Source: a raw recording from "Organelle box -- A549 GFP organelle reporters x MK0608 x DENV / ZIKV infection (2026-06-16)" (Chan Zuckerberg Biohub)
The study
Live A549 human lung adenocarcinoma cells carry one GFP organelle marker and one mCherry virus reporter. Wells combine dengue, Zika or no infection with MK-0608, described as an inhibitor of viral genome replication, or its solvent DMSO.

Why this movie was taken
It is one of 16 fields from well D2 (dengue virus, MK-0608 at 30 µM), collected for comparison with infected DMSO and uninfected wells with either treatment; fields may overlap and are not independent replicates. Top left: GFP-TOMM20, mitochondrial outer membrane (maximum projection, perhaps not the cells' whole depth). Top right: label-free phase, one plane. Bottom left: mCherry pAL40, dengue infection sensor; from general knowledge, not the record, such sensors are anchored in the endoplasmic reticulum and move into the nucleus once cut by the viral protease. Bottom right: merge, GFP green, mCherry magenta. Spinning-disk confocal, 0.353 µm per pixel, gamma 0.7, fixed contrast; bright parts can saturate. Only four frames, at 0, 6, 12 and 18 h after the first, which was a few hours after virus addition (dose not given). Cells can move, divide or detach unseen between frames; bleaching, drift and focus are uncorrected.

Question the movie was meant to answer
With dengue virus and MK-0608 both present, do the sensor's distribution, the mitochondria and the cells change over 18 h, and if so, how and in which cells?

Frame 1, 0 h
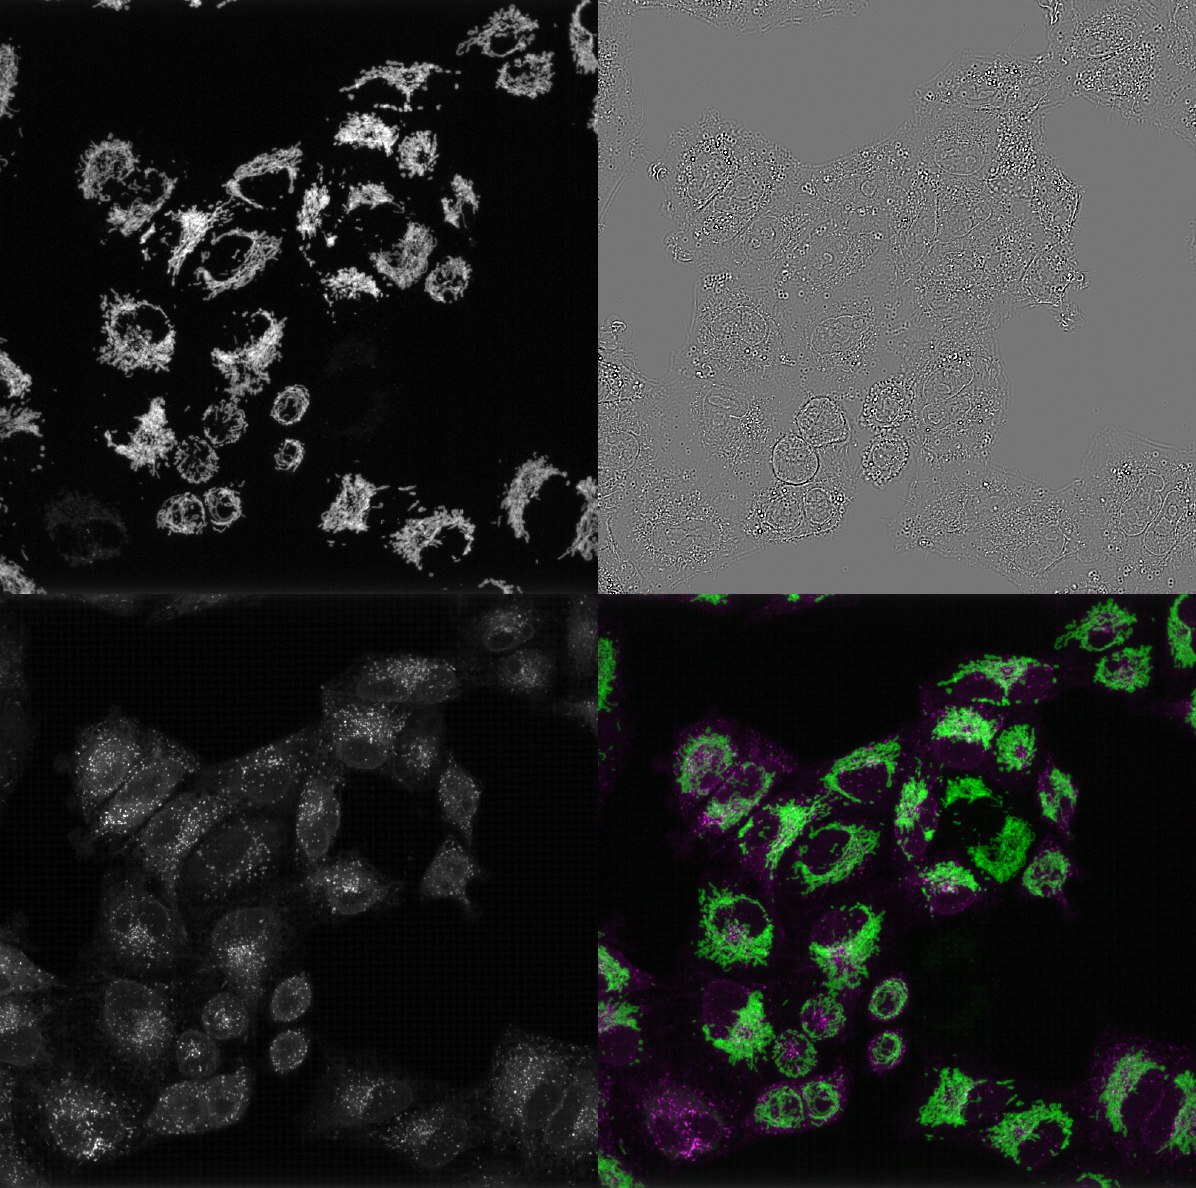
These A549 lung cells have been exposed to dengue virus, whose RNA genome is translated at the endoplasmic reticulum (ER) into a polyprotein cut by the viral NS2B-NS3 protease. The viral polymerase then copies the genome, multiplying the protease. MK-0608, known elsewhere as a nucleoside analogue that stops that polymerase, should leave only the little protease translated from incoming genomes. The sensor, if built like similar ones, stays on the ER until cleaved, then enters the nucleus, so the test is whether nuclei brighten and whether mitochondria, which dengue can remodel, change.

At this early time no nucleus stands out as strongly sensor-filled. The sensor lies in a diffuse haze and bright, often juxtanuclear puncta, perhaps endosomal, lysosomal or aggregated reporter. Some nuclei carry a weak haze, the baseline for later comparison, which may be uncleaved leakage or signal projected from above and below.

TOMM20 outlines filamentous mitochondria packed around nuclei, without widespread fragmentation. Most cells are spread in a patch; several small, rounded cells lie in pairs, probably recent daughters, with mitochondria ringing their centres. Expression varies: one cell has abundant sensor but little TOMM20, while a strongly TOMM20-positive neighbour pair in the patch has almost no sensor and cannot report infection.

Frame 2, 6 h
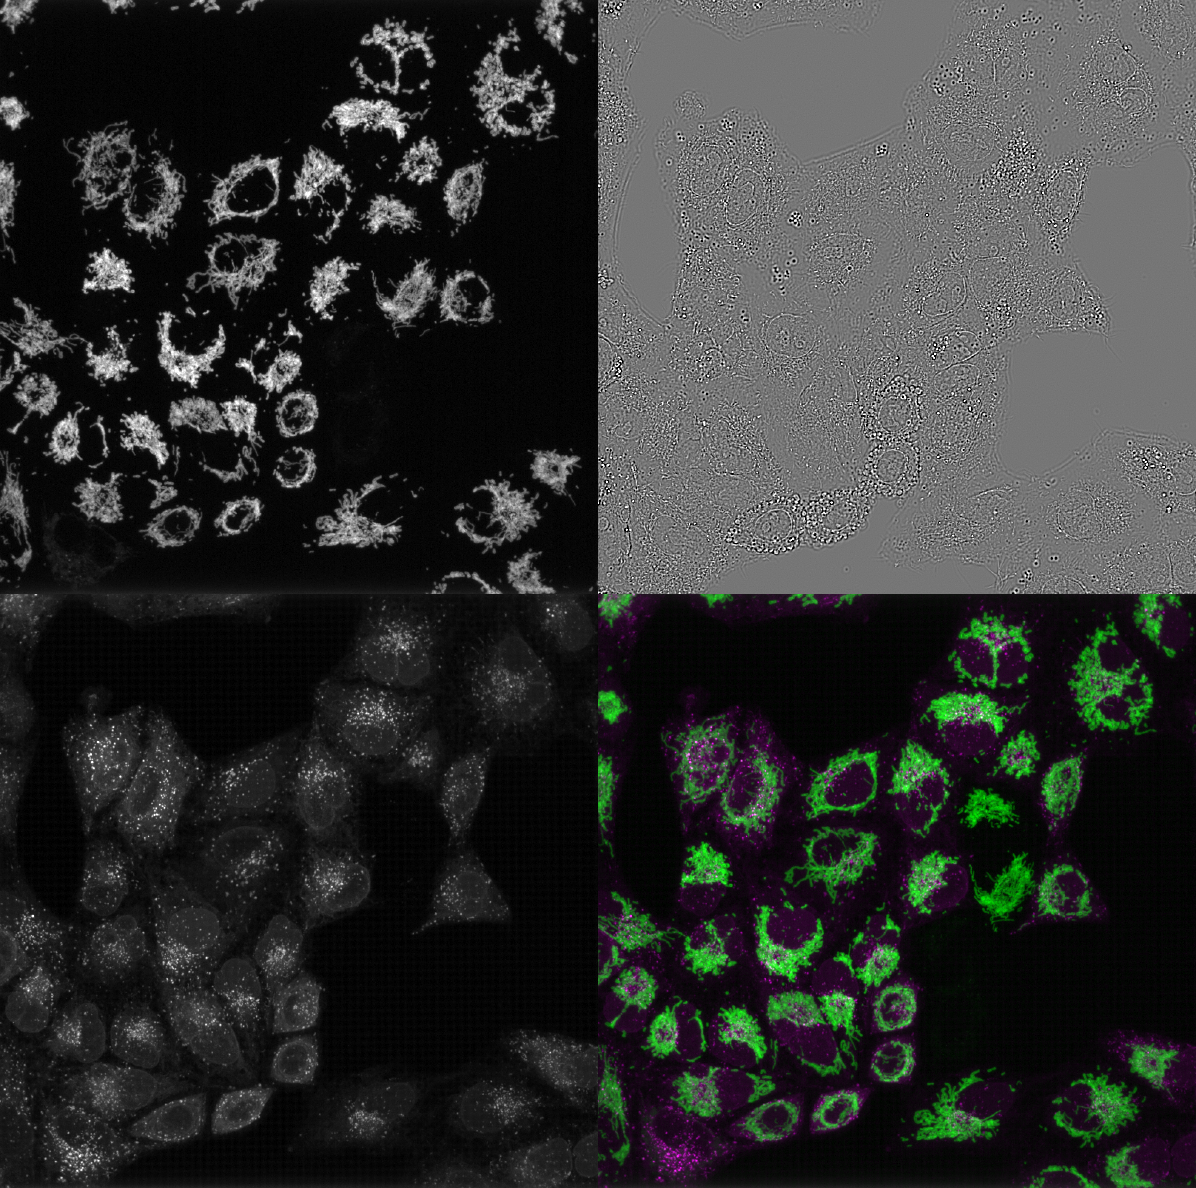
The infection readout stays low: about 6 h on, the sensor still lies mainly in cytoplasmic haze and puncta, often clustered beside the nucleus, and no nucleus fills strongly. Several nuclei in the crowded patch show a smooth, faint haze, near the level seen in uninfected fields, although a slight early release cannot be excluded. A dengue-infected vehicle field already has several clearly filled nuclei at this time. The silence here is therefore not explained by time alone and fits MK-0608 slowing the build-up of protease, although one field per well cannot exclude uneven infection.

Meanwhile the cells keep growing and moving. The lower small pair has separated and elongated, and the pair beside it has enlarged but stays compact, supporting the idea that these were recent daughters spreading after division. Many more cells now crowd the patch's lower left, probably through both division and migration.

TOMM20 shows mitochondria still filamentous, with long threads loosening outward in several spread cells, so there is no general fragmentation or collapse. The sensor-poor pair persists and remains uninformative about infection.

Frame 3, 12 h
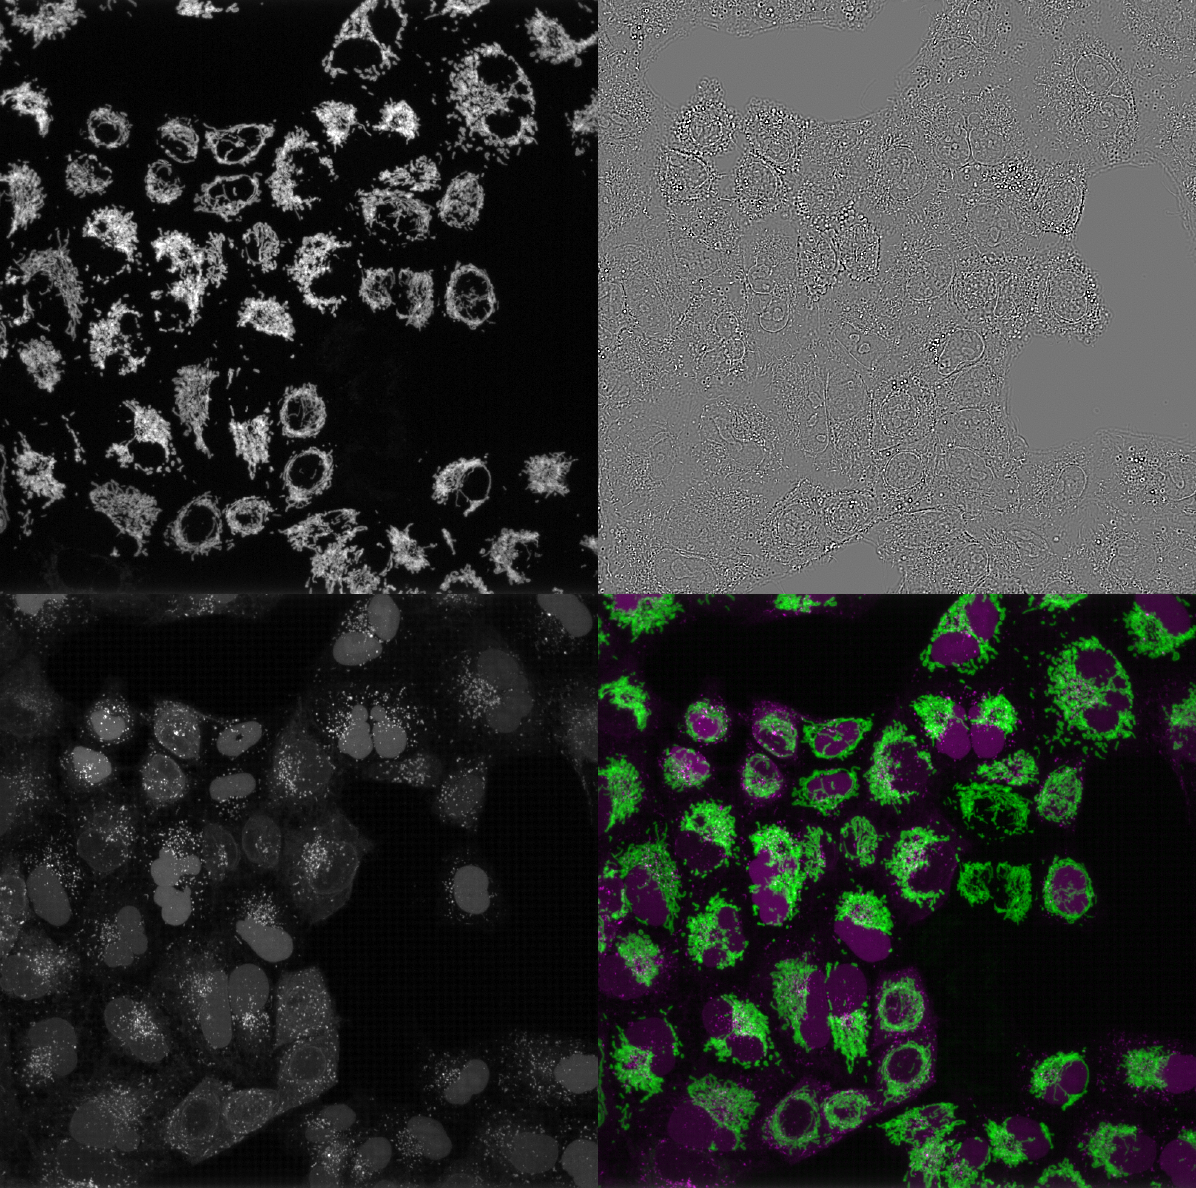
Dengue protease has probably begun cutting the sensor in many cells: smooth mCherry now fills about twenty nuclei while those cells' cytoplasmic haze has thinned, as expected if cleaved reporter leaves the ER. Puncta persist beside filled nuclei, suggesting a pool that is not readily released. MK-0608 has not kept the readout silent, but it has probably held it back: in an infected vehicle field at this time nearly all sensor-positive nuclei are filled. Uninfected fields, with or without the drug, show no such filling, which argues against nonspecific cutting. Protease from incoming genomes could still cut sensor cumulatively, or replication could be leaking through.

The response is uneven. The two former small pairs at the patch's lower edge have spread, yet keep sensor in the cytoplasm, mostly around darker nuclei. At the upper left, four spread cells have probably divided into four smaller pairs. Two of these pairs have clearly filled nuclei in both cells and the others only weakly filled ones, so infection signal and proliferation coexist.

TOMM20 still shows threads, alongside shorter pieces in some cells, but no collapse specific to sensor-filled nuclei. One sensor-poor cell has probably divided too; these cells remain uninformative.

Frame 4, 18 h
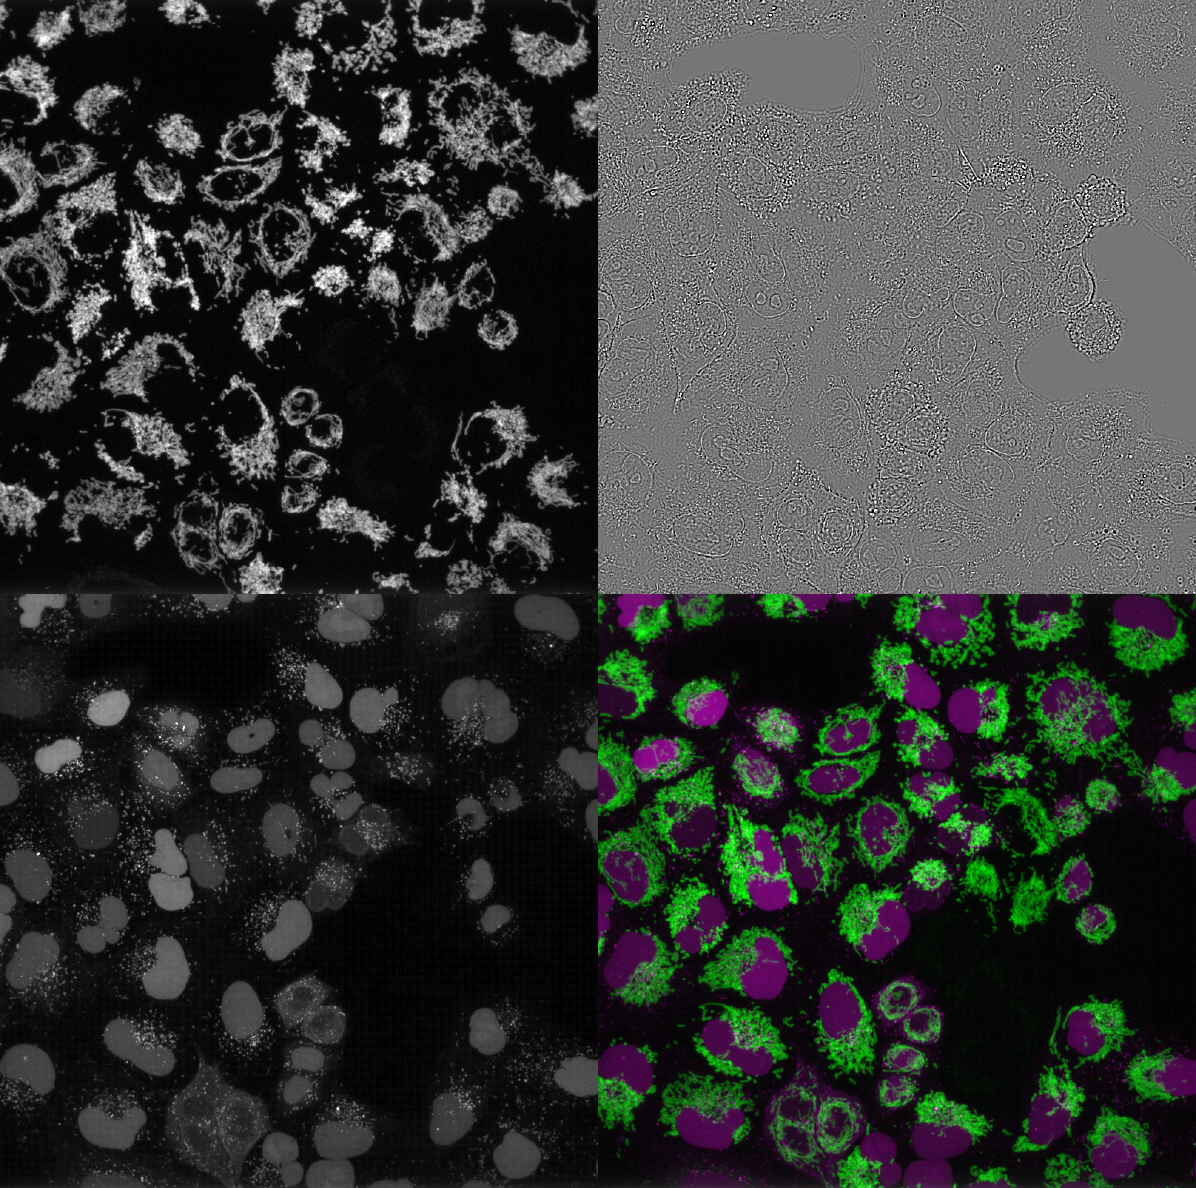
The sensor's shift from ER to nucleus has gone further: most sensor-expressing nuclei, nearly fifty, are now smoothly filled against a thinner cytoplasmic haze, while puncta remain beside many. Nuclei in the three upper-left pairs nearest the patch edge have brightened about 1.3- to 3-fold, so cut reporter keeps accumulating. This weakens any idea that MK-0608 merely left a brief early pulse of signal. Uninfected fields, with or without the drug, still show no such filling, so viral protease is the likely cutter, but whether it comes from incoming genomes or leaky replication stays open.

A minority still holds out. One of the lower-edge pairs has probably divided into four small cells: the upper two keep cytoplasmic sensor, while the lower two have nuclei as filled as those of larger neighbours. The neighbouring pair has enlarged and now holds three nuclei, through a further division or a binucleate cell, with reticular sensor around these darker nuclei, so little cleavage has occurred there. The sensor-filled cell beside the gap has probably divided too, leaving two small cells with filled nuclei, as has the cell just above it, so the readout does not prevent proliferation.

TOMM20 shows short, crowded mitochondria in several cells but long threads in others, including cells with filled nuclei, so no mitochondrial collapse tracks the readout.

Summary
Dengue's genome is translated at the ER into a polyprotein cut by the viral protease, and genome copying multiplies that protease. The sensor probably sits on the ER until cut, then collects in the nucleus, as in a published dengue reporter (PMC9640912). MK-0608, known elsewhere as a polymerase inhibitor active against dengue (PMC4862633), should limit new protease but not translation of incoming genomes. At 0 h the sensor lay in cytoplasmic haze and puncta, with weak nuclear haze at most. At 6 h it was little changed while cells spread and crowded together. Between 6 and 12 h about twenty nuclei filled smoothly and cytoplasmic haze thinned, suggesting that cleaved reporter had accumulated. By 18 h nearly fifty nuclei, most of those expressing sensor, were filled, although a small lower-edge group still held sensor in the cytoplasm. Cell numbers in view rose, probably through division as well as migration, including apparent daughters with filled nuclei. TOMM20 continued to show mitochondria in both long threads and shorter, crowded forms, without general collapse.

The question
Largely answered for the sensor. Its distribution clearly changes: 0 and 6 h show mainly cytoplasmic signal, 12 h shows many filled nuclei, and 18 h shows most. The lower-edge holdouts and the sensor-poor cells are exceptions, the latter being uninformative. A second field of this well follows the same course. In an infected vehicle field several nuclei are filled by 6 h and nearly all by 12 h, while uninfected fields with either treatment show no comparable filling through 18 h. The readout therefore probably needs virus, and MK-0608 probably delays rather than prevents it; one well per condition, sampled by one or two fields, leaves the size of the delay uncertain. What drives the late signal, incoming genomes or leaky replication, needs viral RNA measurement. Mitochondria vary between cells, but the share of short fragments shows no consistent shift over time or from uninfected fields. Dengue protease can cut mitofusins, and cells stably expressing it have fragmented mitochondria (PMC4696832), so subtle or later remodelling could be missed. Cells crowd and probably divide, with no widespread death visible, though detached cells could be missed.

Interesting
1. Probable sister cells share sensor state. At 12 h the upper-left pairs differ from each other but match within each pair, and three still match at 18 h, when the four lower-edge cells split two and two. Sisters may inherit viral genomes, cut sensor, permissiveness or simply sensor expression level. Moderately sure of the pattern, unsure of lineage. Test: frequent imaging with lineage tracking and single-cell viral RNA staining.

2. Puncta persist beside filled nuclei while the haze thins. Uninfected cells have similar puncta, so infection is not needed to make them; they may be mCherry in lysosomes or aggregates that the protease cannot release. Confident they persist, unsure of identity. Test: LAMP1 co-labelling and a cleavage-resistant sensor.

3. Several filled nuclei look lobed or closely paired at 12 and 18 h. Similar shapes appear in the infected vehicle field, so MK-0608 is not required. This could mean binucleation, failed division, infection stress or ordinary A549 variation; projection overlap is possible, and filling makes shape easier to see. Low confidence in a cause. Test: DNA and membrane staining in three dimensions, compared across all four virus and drug conditions.

